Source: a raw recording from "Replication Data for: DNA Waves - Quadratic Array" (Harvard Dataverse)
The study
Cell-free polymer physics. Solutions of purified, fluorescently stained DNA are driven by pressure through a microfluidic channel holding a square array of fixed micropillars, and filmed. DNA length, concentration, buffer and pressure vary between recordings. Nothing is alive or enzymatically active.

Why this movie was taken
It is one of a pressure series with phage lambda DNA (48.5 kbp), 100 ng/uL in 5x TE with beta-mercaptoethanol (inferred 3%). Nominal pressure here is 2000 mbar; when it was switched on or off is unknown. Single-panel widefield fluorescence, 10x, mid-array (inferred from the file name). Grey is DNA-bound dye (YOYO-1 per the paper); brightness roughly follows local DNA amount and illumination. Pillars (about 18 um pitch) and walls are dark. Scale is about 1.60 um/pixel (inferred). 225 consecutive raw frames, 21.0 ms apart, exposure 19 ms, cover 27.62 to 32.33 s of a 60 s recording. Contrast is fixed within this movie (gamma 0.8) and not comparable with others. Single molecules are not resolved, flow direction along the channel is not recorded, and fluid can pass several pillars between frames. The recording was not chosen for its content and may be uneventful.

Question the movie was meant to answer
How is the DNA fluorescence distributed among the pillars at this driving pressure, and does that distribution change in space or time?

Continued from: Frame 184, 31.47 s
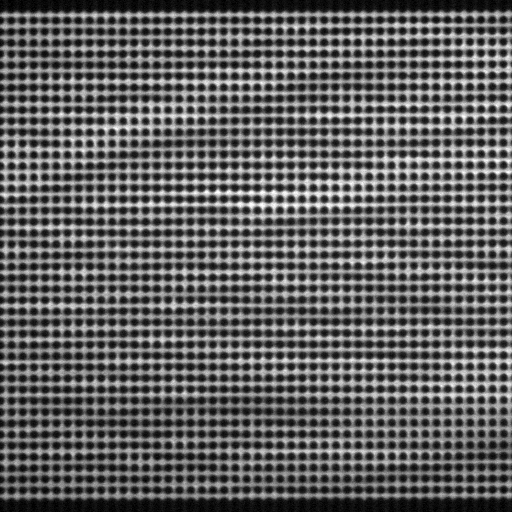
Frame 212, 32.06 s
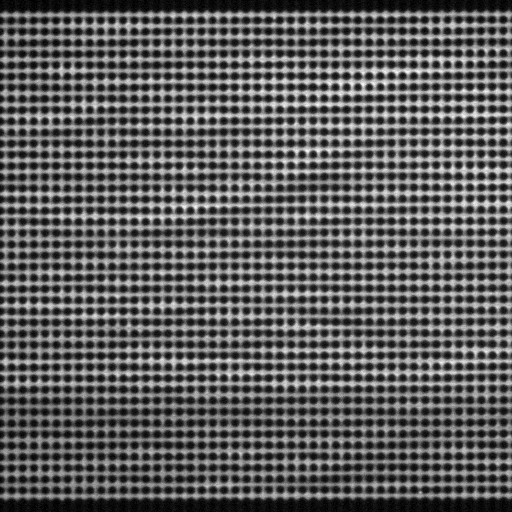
The DNA stays in a lull: for about 0.6 s only weak, slow patches cross the array, and no compact, strongly enriched core is seen. The mirror partner lingers at the exit beside the formerly quieter wall, nearly stationary, until about 31.57 s, then fades. The entry patch keeps its staggered form and advances five or six pillars by 31.57 s, near 1 mm/s, and faint diagonals of the other slant join it around 31.55 to 31.64 s. The mid-array enrichment moves to the exit and fades by 31.76 s.

From about 31.78 s the formerly quieter half carries a long, faint diagonal of modest gap filling, reaching farther downstream toward the first-front wall. It moves at about 1 mm/s and is breaking up by 31.95 s. At 32.06 s a broken diagonal with the same slant crosses the first-front half.

Weak bands at about 1 mm/s thus recur, like the diagonal at 28.69 s, while richer bands often moved at 3 to 6 mm/s. Perhaps stronger tension fluctuations travel faster, but varying inflow is not excluded. The long lull argues against a fixed period.

At the opposite wall, the spot site brightens again until 31.89 s and is empty by 31.93 s, a further cycle of probable DNA build-up and release.

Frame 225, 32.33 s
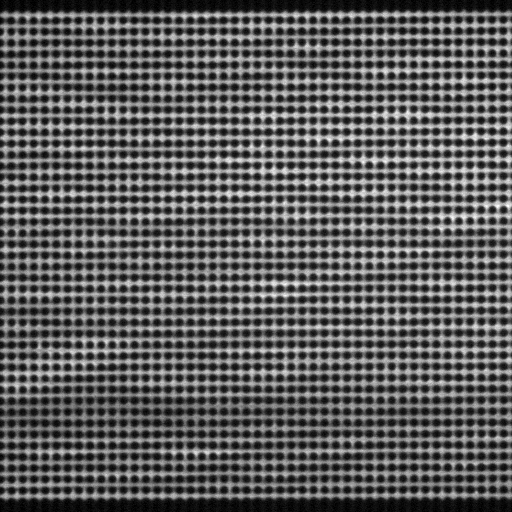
The DNA stays in the weak regime, but the formerly quieter half sends through one clearer oblique band. A poorer zone at the entry end there at 32.10 s is followed at 32.14 s by a gap-filled diagonal with depleted solution ahead, reaching farther downstream toward the first-front wall, as the weak diagonals before it did. It lengthens across lanes and advances about four or five pillars by 32.20 s, near 1.3 mm/s, then breaks into separate patches by 32.29 to 32.33 s. Another modest patch with the same slant now stands at the entry end.

Even weak bands thus pair enrichment with depletion and move slower than most strong ones, probably because smaller tension differences gather fewer chains.

Over the recording, DNA is redistributed irregularly at constant nominal pressure: strong bands of either slant, then long lulls, without a fixed period. That fits intermittent viscoelastic waves, but fluorescence alone shows neither chain tension nor whether unevenness begins upstream.

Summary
The system is a solution of long, flexible lambda DNA at about twice its overlap concentration [PMC6465312], driven through fixed posts. Flow between posts should stretch the chains, and their slow recoil stores tension that can react back on the flow. No enzyme or cell acts here; the DNA's elasticity is the likely source of the patterns.

From 27.62 to about 29.9 s, DNA stayed richer in lanes than in sheltered gaps, with fluctuating streaks, oblique patches drifting near 1 mm/s, and compact clumps racing along one wall at 20–25 mm/s (27.64–27.68, 28.90 s). From about 30.0 s the whole field was depleted; at 30.14–30.16 s a DNA-rich front entered, and its core had mostly left by 30.25 s. Two oppositely tilted bands followed at 30.67–30.73 s, reorganising into a long oblique band by 30.84–30.90 s, then a compact core at 31.03 s. A band of opposite slant crossed at 31.19–31.43 s. From 31.47 to 32.33 s mostly weak, slow bands passed. Tension-coupled waves are the probable cause; uneven inflow remains possible.

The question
The movie answers the distribution question clearly and its cause only partly. At nominally 2000 mbar, DNA is present throughout the array but uneven, with gaps within rows giving about 0.7 of the lane signal, against about 0.9 at 41 mbar, where the field is also nearly steady. This distribution changes strongly in space and time. Enriched bands, often paired with depleted zones, move downstream mostly at about 1–6 mm/s, with a faster wall tip at first; they appear slower than the DNA itself, at least near the wall. The clearest evidence is at 30.16, 30.73 and 31.03 s; 32.33 s shows weak patchiness again. Slant and strength vary, without a fixed period. Brightening toward the exit end is optical, being alike at all pressures; the poorer lanes nearer one wall are probably largely real. Fluorescence shows neither tension nor whether bands start upstream. In related work at higher concentration, waves needed about 50 pillar rows to form and were lost when posts were disordered [PMC10893274], which favours an origin within the array.

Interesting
1. DNA fills sheltered gaps as a band passes, then leaves them dim behind lane streaks (31.03 s). Gaps also filled in depleted solution (30.00–30.10 s), so richer inflow alone does not explain it. Related square arrays show DNA accumulating in, and shedding from, vortices in these gaps [PMC10893274]. I am confident of the pattern, less so of vortices here. Faster, high-magnification imaging with tracer beads could test this.

2. Bands switch slant, and neighbouring bands move unequally (30.73, 31.34 s), suggesting local coupling rather than one channel-wide wave. Mirrored waves are equally likely around round posts [PMC10603618]. Confidence is moderate, because inflow could impose both. Imaging the inlet simultaneously, and diluting DNA below overlap at matched flow rate, would help.

3. DNA is caught and released. A strand slowed inside a band, left a fleck hooked at one post from 30.73 s, and apparently unhooked by 30.90 s. At the opposite wall a fixed spot grew and vanished repeatedly (lost at about 29.13, 30.02 and 31.93 s). Confidence in capture is fairly high, in composition low: entangled or aggregated chains, or concatemers joined by lambda's complementary ends. Related protocols heat and quench lambda to remove concatemers [PMC9611613]; comparing treated and untreated DNA would test that.

